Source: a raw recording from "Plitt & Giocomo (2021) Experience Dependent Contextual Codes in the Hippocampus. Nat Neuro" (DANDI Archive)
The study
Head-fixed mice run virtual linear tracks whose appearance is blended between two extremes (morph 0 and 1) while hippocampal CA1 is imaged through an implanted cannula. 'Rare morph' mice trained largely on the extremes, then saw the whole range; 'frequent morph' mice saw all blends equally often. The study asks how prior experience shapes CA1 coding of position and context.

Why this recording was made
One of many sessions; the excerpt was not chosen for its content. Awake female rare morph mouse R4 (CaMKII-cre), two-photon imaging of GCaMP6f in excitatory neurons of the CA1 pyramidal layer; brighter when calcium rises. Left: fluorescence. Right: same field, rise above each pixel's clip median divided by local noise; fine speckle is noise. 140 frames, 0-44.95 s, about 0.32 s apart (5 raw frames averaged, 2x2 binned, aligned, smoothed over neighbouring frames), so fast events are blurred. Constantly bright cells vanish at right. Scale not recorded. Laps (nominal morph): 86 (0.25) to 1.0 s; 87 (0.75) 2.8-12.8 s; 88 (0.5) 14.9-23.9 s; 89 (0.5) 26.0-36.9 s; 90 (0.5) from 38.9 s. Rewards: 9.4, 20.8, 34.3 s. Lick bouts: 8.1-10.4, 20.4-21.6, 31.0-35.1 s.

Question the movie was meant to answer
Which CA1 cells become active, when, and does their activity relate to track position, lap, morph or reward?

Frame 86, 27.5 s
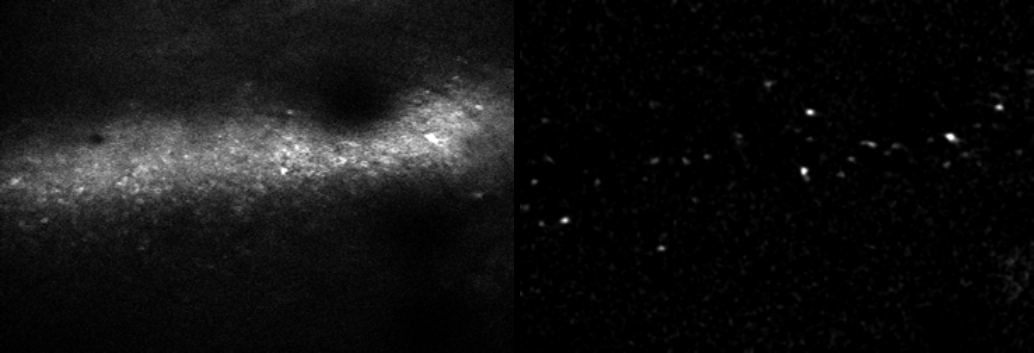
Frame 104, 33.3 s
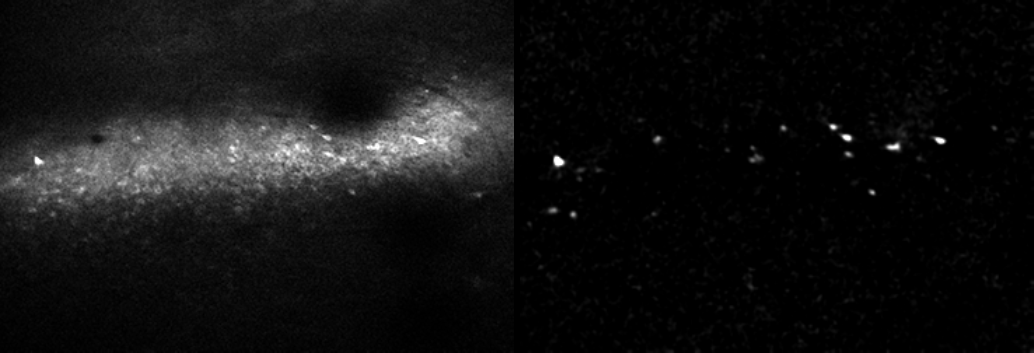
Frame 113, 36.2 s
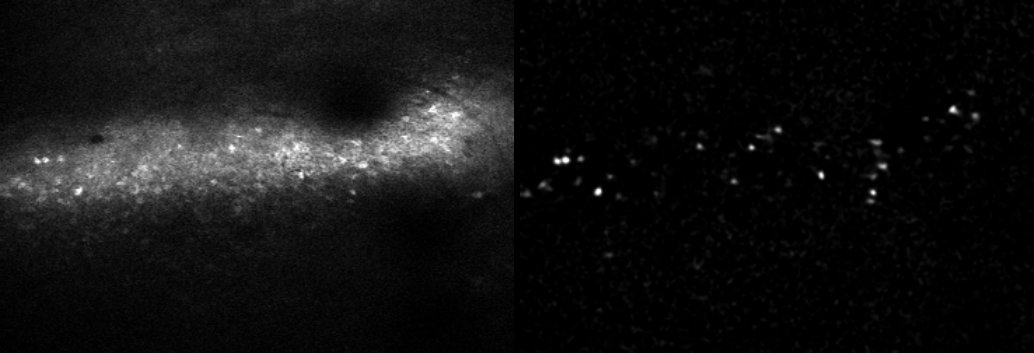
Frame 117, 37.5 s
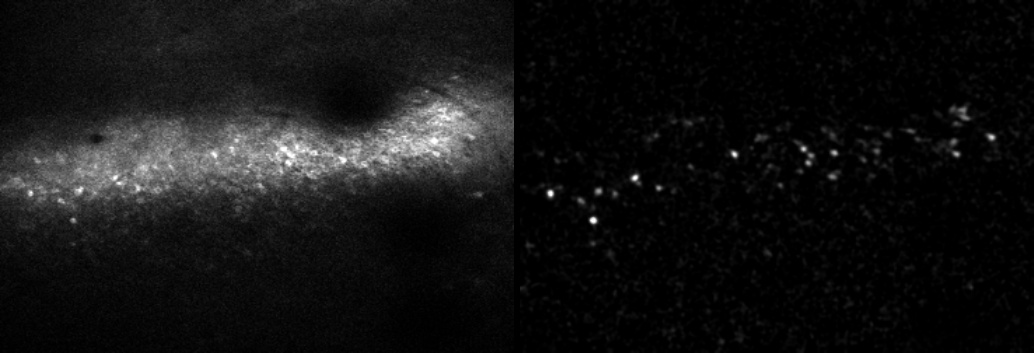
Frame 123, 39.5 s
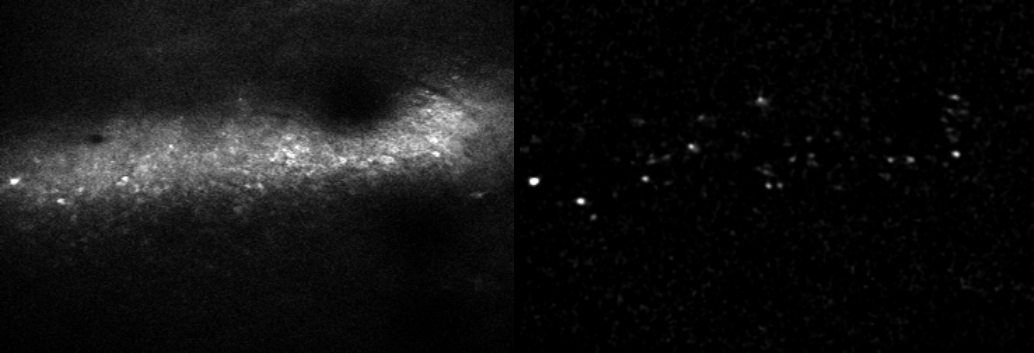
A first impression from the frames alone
Lap 89's deviant episode appears to reuse two cells from the end of lap 86 (morph 0.25). Frames, matched by eye: the far-end cell sustained from about 32 to 35.6 s in lap 89 lies at the site of a far-end cell active at 0-1 s in lap 86. The deeper cell strong from 35.6 to 37.2 s lies at the site of lap 86's brightest cell. Neither is evident at the end of laps 87 or 88. The notes linked only the second cell. Inference: the unfamiliar ensemble at 33-36 s may be partial retrieval of the low-morph map and not merely an effect of lingering near reward. Most other lap 86 cells do not return, so any retrieval is incomplete.

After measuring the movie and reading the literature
Two returning cells do not revive earlier map
Two mouse brain cells bright at the end of one virtual lap do light up again at the end of a later lap, but the rest of that lap's active group does not come back, and one of the two also fires on the approach to reward in the laps between, so there is no good sign that an earlier map was revived.

The claim is that an ambiguous lap (89, morph 0.5) reuses two neurons from the end of a low-morph lap (86), hinting at partial recall of the low-morph map. The deciding test, templates from many low- and high-morph laps, cannot be run: the clip holds one low-morph lap end, from about 398 cm on.

The observation holds. After motion correction the left-end cell A and the deeper cell B match between laps 86 and 89 (r up to 0.97 and 0.94). Both are clear at 2 of 4 lap ends, 86 and 89, and not at the ends of 87 and 88. The faint glow at B's site in those two laps is probably a neighbour 2 px away.

The interpretation does not hold up. A is not a low-morph cell: it rises on 3 of 4 filmed reward approaches (laps 87 at morph 0.75, 88 and 89 at 0.5; not lap 90, followed to about 297 cm), from about 226-231 cm each time. These onsets come before the recorded licking and slowing. Whether reward, position or another cue drives it is untested. Tissue motion or focus does not explain it, although A correlates 0.5 with the small sideways shift: A is high without shift in lap 86 and at its onsets, and 41 quiet neighbours do not follow it.

More broadly, lap 86's active group does not return. Lap-end patterns correlate 0.08 for 86/89 against 0.66 and 0.71 for 89 with 87 and 88 (bootstrap for 86/89 -0.07 to 0.29). Shared cells are at or near chance, slightly above it at low thresholds. The unusual 33-35.5 s pattern has r 0.00 with lap 86's end. The measure can see a returning map: it does so for same-morph laps in 4 of 4 movies that have them (r 0.45-0.71). Cross-morph pairs are near zero in 17 of 20, the main exceptions being 0.75 against 0.5 in this same movie.

Evidence against my reading: A stays on past 390 cm only in laps 86 and 89, with a similar decline; B is specific to those laps; lap 89 at 349-391 cm really departs from lap 88 and partly from 87. I therefore leave about 6-7% for a small fragment of retrieval.

Reward-referenced CA1 cells are known on comparable tracks (PMC12229899), and behavioural state alters CA1 codes (PMC9076532). The source paper could not be opened. What is left as new is a description of two variable cells in one excerpt of one mouse.

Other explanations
1. Partial retrieval of the low-morph map: about 7%. For: A's late activity and B are both at the ends of laps 86 and 89 only; slight low-threshold overlap. Against: A fires at high morph earlier in the lap; lap-end and 33-35.5 s ensembles do not resemble lap 86; lap 89 matches laps 87/88 before 32 s and after 36 s.
2. Cells variable at the end of the track, unrelated to morph: part of the best explanation; four lap ends cannot separate this from morph preference for B.
3. Prolonged firing after a late or distant reward, shared by laps 86 and 89: possible for A, untestable because lap 86's reward was not filmed.
4. Motion or focus: A's trace correlates 0.5 with the x shift, since the field moves about 0.4 px around reward. But A is high with no shift in lap 86, at each onset and at the end of lap 89; the plane match stays 0.89-0.92 and 41 quiet cell bodies do not follow A (median r -0.01). Largely excluded.
5. Overlapping cells: excluded as the cause of the 86/89 matches; it does explain the faint 'B' in laps 87/88.

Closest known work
Nearest opened: PMC12229899 (Sosa, Plitt & Giocomo 2025; passages). Same: virtual 450 cm track, CA1 two-photon, a subpopulation firing relative to reward. Differs: reward moved rather than morph blended; many cells and mice. Left as new: only the description of two cells over five partly filmed laps.
PMC9076532 (passages): CA1 codes change when mice disengage on an unchanged track. Differs: disengagement, no return of another map.
PMC9065029 (passages): morphed open fields, dynamic attractor-like responses. Differs: days, freely moving.
PMC7282808 (abstract in search only): remapping as hidden-state inference.

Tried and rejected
A factorisation suggested two cells at A's site; after motion correction the shapes matched, so this was dropped, except that a second source near (41,162) may add light at the clipped 33-36 s peak. The first traces suggested B itself fires weakly at the ends of laps 87/88; the 2 px offset argues for a neighbour, so B was not dismissed that way. Corrections to my first draft: 'A fires on every filmed approach' became 3 of 4; 'no cross-morph return' was wrong (87/88 and 87/89 are strong); 'B returns alone' became B plus A at the lap end; the 'decay tail' account of lap 86 is now only a possibility. The ROI detector misses A; A was added by hand in checks. Raw-data handling: averaging 5 frames and smoothing blur timing by about 0.3 s; binning may merge neighbours; clipping hides A's true peak; the clip start cuts lap 86. None creates the 86/89 match, but the excerpt's single low-morph lap end could create an apparent low-morph specificity.

